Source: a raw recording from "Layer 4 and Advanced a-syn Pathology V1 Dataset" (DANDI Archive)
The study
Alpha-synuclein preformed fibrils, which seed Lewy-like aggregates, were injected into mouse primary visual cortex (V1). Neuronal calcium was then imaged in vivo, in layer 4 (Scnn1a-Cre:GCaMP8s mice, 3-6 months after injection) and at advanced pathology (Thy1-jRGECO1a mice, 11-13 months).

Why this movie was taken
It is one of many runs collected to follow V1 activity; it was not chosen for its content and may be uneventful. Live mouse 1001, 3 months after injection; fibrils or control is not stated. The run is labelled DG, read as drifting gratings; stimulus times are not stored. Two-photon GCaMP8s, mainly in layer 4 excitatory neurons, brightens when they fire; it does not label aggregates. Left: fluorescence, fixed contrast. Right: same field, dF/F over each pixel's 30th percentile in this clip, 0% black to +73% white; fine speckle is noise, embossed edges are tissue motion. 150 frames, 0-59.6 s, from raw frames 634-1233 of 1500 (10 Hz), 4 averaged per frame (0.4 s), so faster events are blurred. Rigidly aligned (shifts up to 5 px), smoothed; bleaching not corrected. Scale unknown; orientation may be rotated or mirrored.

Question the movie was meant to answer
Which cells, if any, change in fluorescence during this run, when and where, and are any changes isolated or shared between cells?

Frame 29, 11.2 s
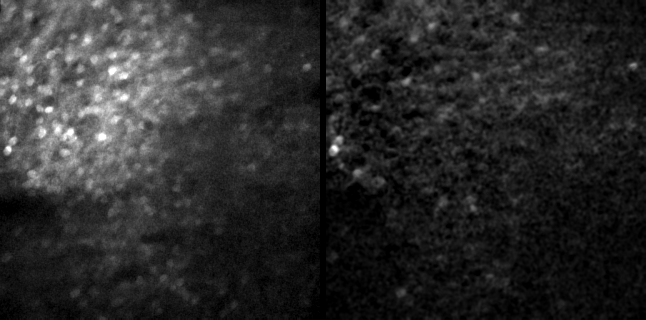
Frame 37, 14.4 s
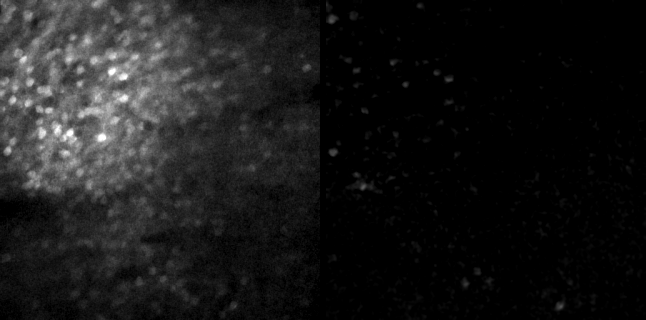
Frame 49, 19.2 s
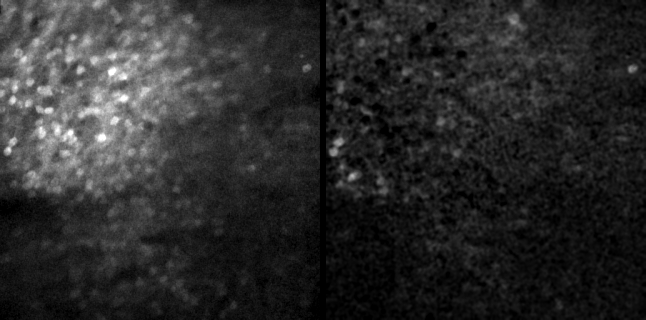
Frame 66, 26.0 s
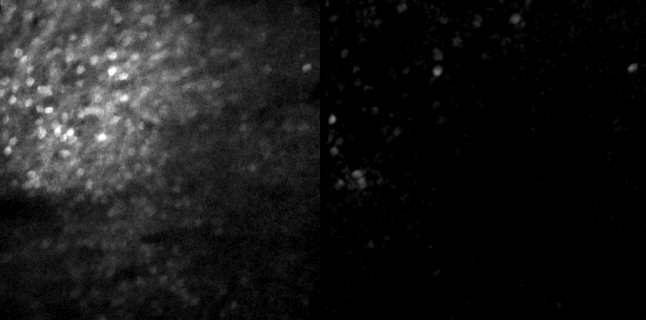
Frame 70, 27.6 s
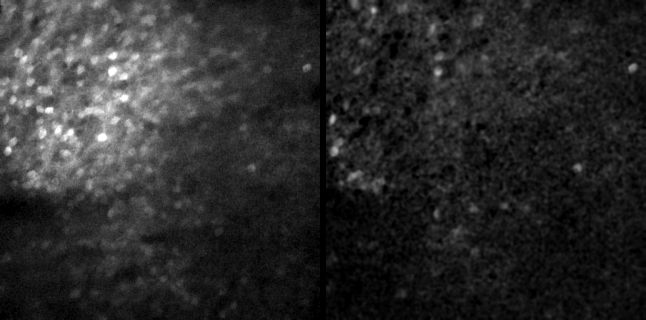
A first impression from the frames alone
The outer-edge pair recurs about every 4 s, out of step with the distant neuron. Seen: the outer-edge cell is bright at 11.2-11.6, 15.2, 19.2 (modest), about 23.6 (modest), 27.2-27.6 and 29.6-31.6 s, and weaker at 13.6-14.4, 18.4, 20.4, 22.0 and 26.0 s. Its adjoining cell often joins (11.2, 19.2, 23.6, 30.4 s). The distant cell's rises at 12.8, 16.8, 20.8 and 24.8 s fall mostly between these. Inference: two populations may prefer opposite halves of one cycle, such as grating versus blank or two alternating directions, and together could help explain why the shared signal rises about every 2 s. Both series are short, peaks vary in height, and the last episode is prolonged, so chance alignment is a real alternative.

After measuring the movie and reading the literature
Neurons keep a shared four-second visual stimulus rhythm
Many cells keep time with a 4-second cycle that is probably the grating schedule, while the reported alternation between an edge pair and a distant cell is loose, lasts only about the first 32 s, and then turns into joint firing.

The reader's decisive test, a cross-correlation trough at zero lag between the edge cell and the distant cell, came out against stable alternation. Zero-lag correlation is near zero before 32 s (-0.03, -0.06) and clearly positive after it (+0.45). The stimulus logs that would settle the cause are not stored.

The flashes themselves are real. The edge cell peaks at 11.6, 15.2, 19.2, 23.2, 28.0 and 31.2 s, all 5 intervals 3.2-4.8 s, and its neighbour follows (r=0.76). Before 32 s the pair does show side peaks near half a cycle (0.36 at 2.0 s; 0.40 at 1.6 s), with a lag of 1.64 s (95% 1.14-2.23), so the reader saw something. But of the distant cell's 10 peaks in the window, 4 fall within 0.4 s of an edge peak, and after 32 s the lag shortens to 0.73 s. At 48.4 s both peak together.

The 4-s rhythm has firmer support from the population. Timing in one half of the clip predicts the other best at 4.0 s in 4 of 4 grating-labelled movies (three mice) and not in 2 of 2 spontaneous movies. Locked cells number 170 of 628 against 0 of 376. Timed from each run's first raw frame, 162 of 165 locked cells peak in the same 2.4-s arc, and movie means agree (p=0.03), which they do not when timed from clip start (p=0.63). Because 4.0 s is exactly ten averaged frames, encoding was considered; two other movies do show 4-s frame-change energy, but run-start alignment and silent spontaneous controls argue for a stimulus. Motion in this movie is not 4-s locked.

Within the cycle, this movie's locked cells form two timing groups 1.24 s apart, with edge and distant in different groups. That recurs in the other run of mouse 1001, not as clearly in the other two mice. Onset, sustained or offset responses, or different tuning, are untested ideas.

Cautions: the edge cell's 4-s part is about 6% beside irregular events of 30-75%; shuffling its peak intervals does not reject chance; neuropil cycles too, and the neighbour fails after full regression (p=0.10), although edge (p=0.011) and distant (p<0.001) pass.

Nearest known work is grating-driven layer 4 imaging (PMC7092962). The record reports no results and no source paper was found. Treatment is unstated, so nothing here bears on synuclein. The useful by-product is a probable 4.0-s stimulus clock for these files.

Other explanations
1. Opposite halves of the cycle (first reader): allowed in 0-32 s (lag 1.64 s, 95% 1.14-2.23; 53% of bootstraps within 1.6-2.4 s; side peaks near +/-2 s); against: no zero-lag trough, in-step after 32 s (r=+0.45), phase groups 1.24 s apart. About 25% as a stable property.
2. Chance alignment of the pair's individual peaks: not rejected by interval shuffle for edge (p=0.09-0.19). About 30% for the peak-by-peak pattern; a few per cent for the population clock.
3. Neuropil spill or oversubtraction: neuropil cycles at 4 s too (phase near edge's). Edge survives full regression (p=0.011), distant survives (p<0.001), neighbour does not (p=0.10). Group medians stay apart without subtraction (-0.71 and +0.29 s), though closer than with it.
4. Screen light in the detector: would add equal counts; amplitude rises from 1.66 (dark) to 4.75 units (bright). A minor part is not excluded.
5. Motion: not 4-s locked in this movie; not tested in others.
6. Encoding or frame averaging: 4.0 s is exactly 10 displayed frames. Frame-change energy is 4-s periodic in 2 of 6 movies (p=0.001, 0.007), not in this one (p=0.74); genuine responses would also cause that. Against a codec cause: timing aligns to run start, not clip start, and spontaneous movies made the same way lack it.

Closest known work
Nearest: PMC7092962 (opened selected passages): two-photon imaging of mouse V1 by depth with drifting gratings (6.5 s, 13 s blank); nearly all layer 4 neurons respond. Same: grating-driven layer 4 responses. Differs: long isolated trials; the passages read show no phase groups on a 4-s clock. What is left as new: only the recovered 4.0-s clock for these files and the two timing groups in mouse 1001.
PMC9072422 (opened selected passages): mouse V1 cells dominated by luminance onset or offset cluster in domains. Same: cells favour different stimulus moments. Differs: mostly layers 2/3, receptive-field kernels.
PMC6971207 (opened selected passages): layer 4 calcium imaging with phase-reversing and drifting gratings, including Scnn1a-Cre mice. Same: layer 4 and gratings. Differs: plasticity with familiarity.
PMC8643497 (opened selected passages): fibril-seeded mice, layer 2/3 somatosensory imaging, hyperactivity and synchrony. Differs in area, layer and question.

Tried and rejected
Needed tests that came out against or were null: zero-lag trough (absent); edge periodogram with AR(2) null (not significant over the whole clip); interval-shuffled peak timing for edge (p=0.09-0.19) and for distant, which often peaks twice a cycle; neighbour after neuropil regression (p=0.10); 2-s rhythm in whole-field light (about 7% of variance near 1.95 s; best-period p 0.19 or more over the whole clip), so the reader's link to a 2-s shared signal is not established. The independent circular-shift null for consistency was not significant in 3 of 4 DG movies (p=0.105, 0.06, 0.595; 1155 p=0.00); it keeps each cell's 4-s rhythm, so the folded test was used instead.
Could not be run: alignment to stimulus logs (not stored), following the pair into the other run (image correlation 0.04), and the remaining raw frames of this run.
Corrected: the first version gave zero-lag r over the whole clip as +0.06 (it is +0.11), omitted the side peaks near half a cycle and the segment change, and was too confident in a fixed 1.3-s lag. Part of a check crashed before the spontaneous movies; rerun in a check.

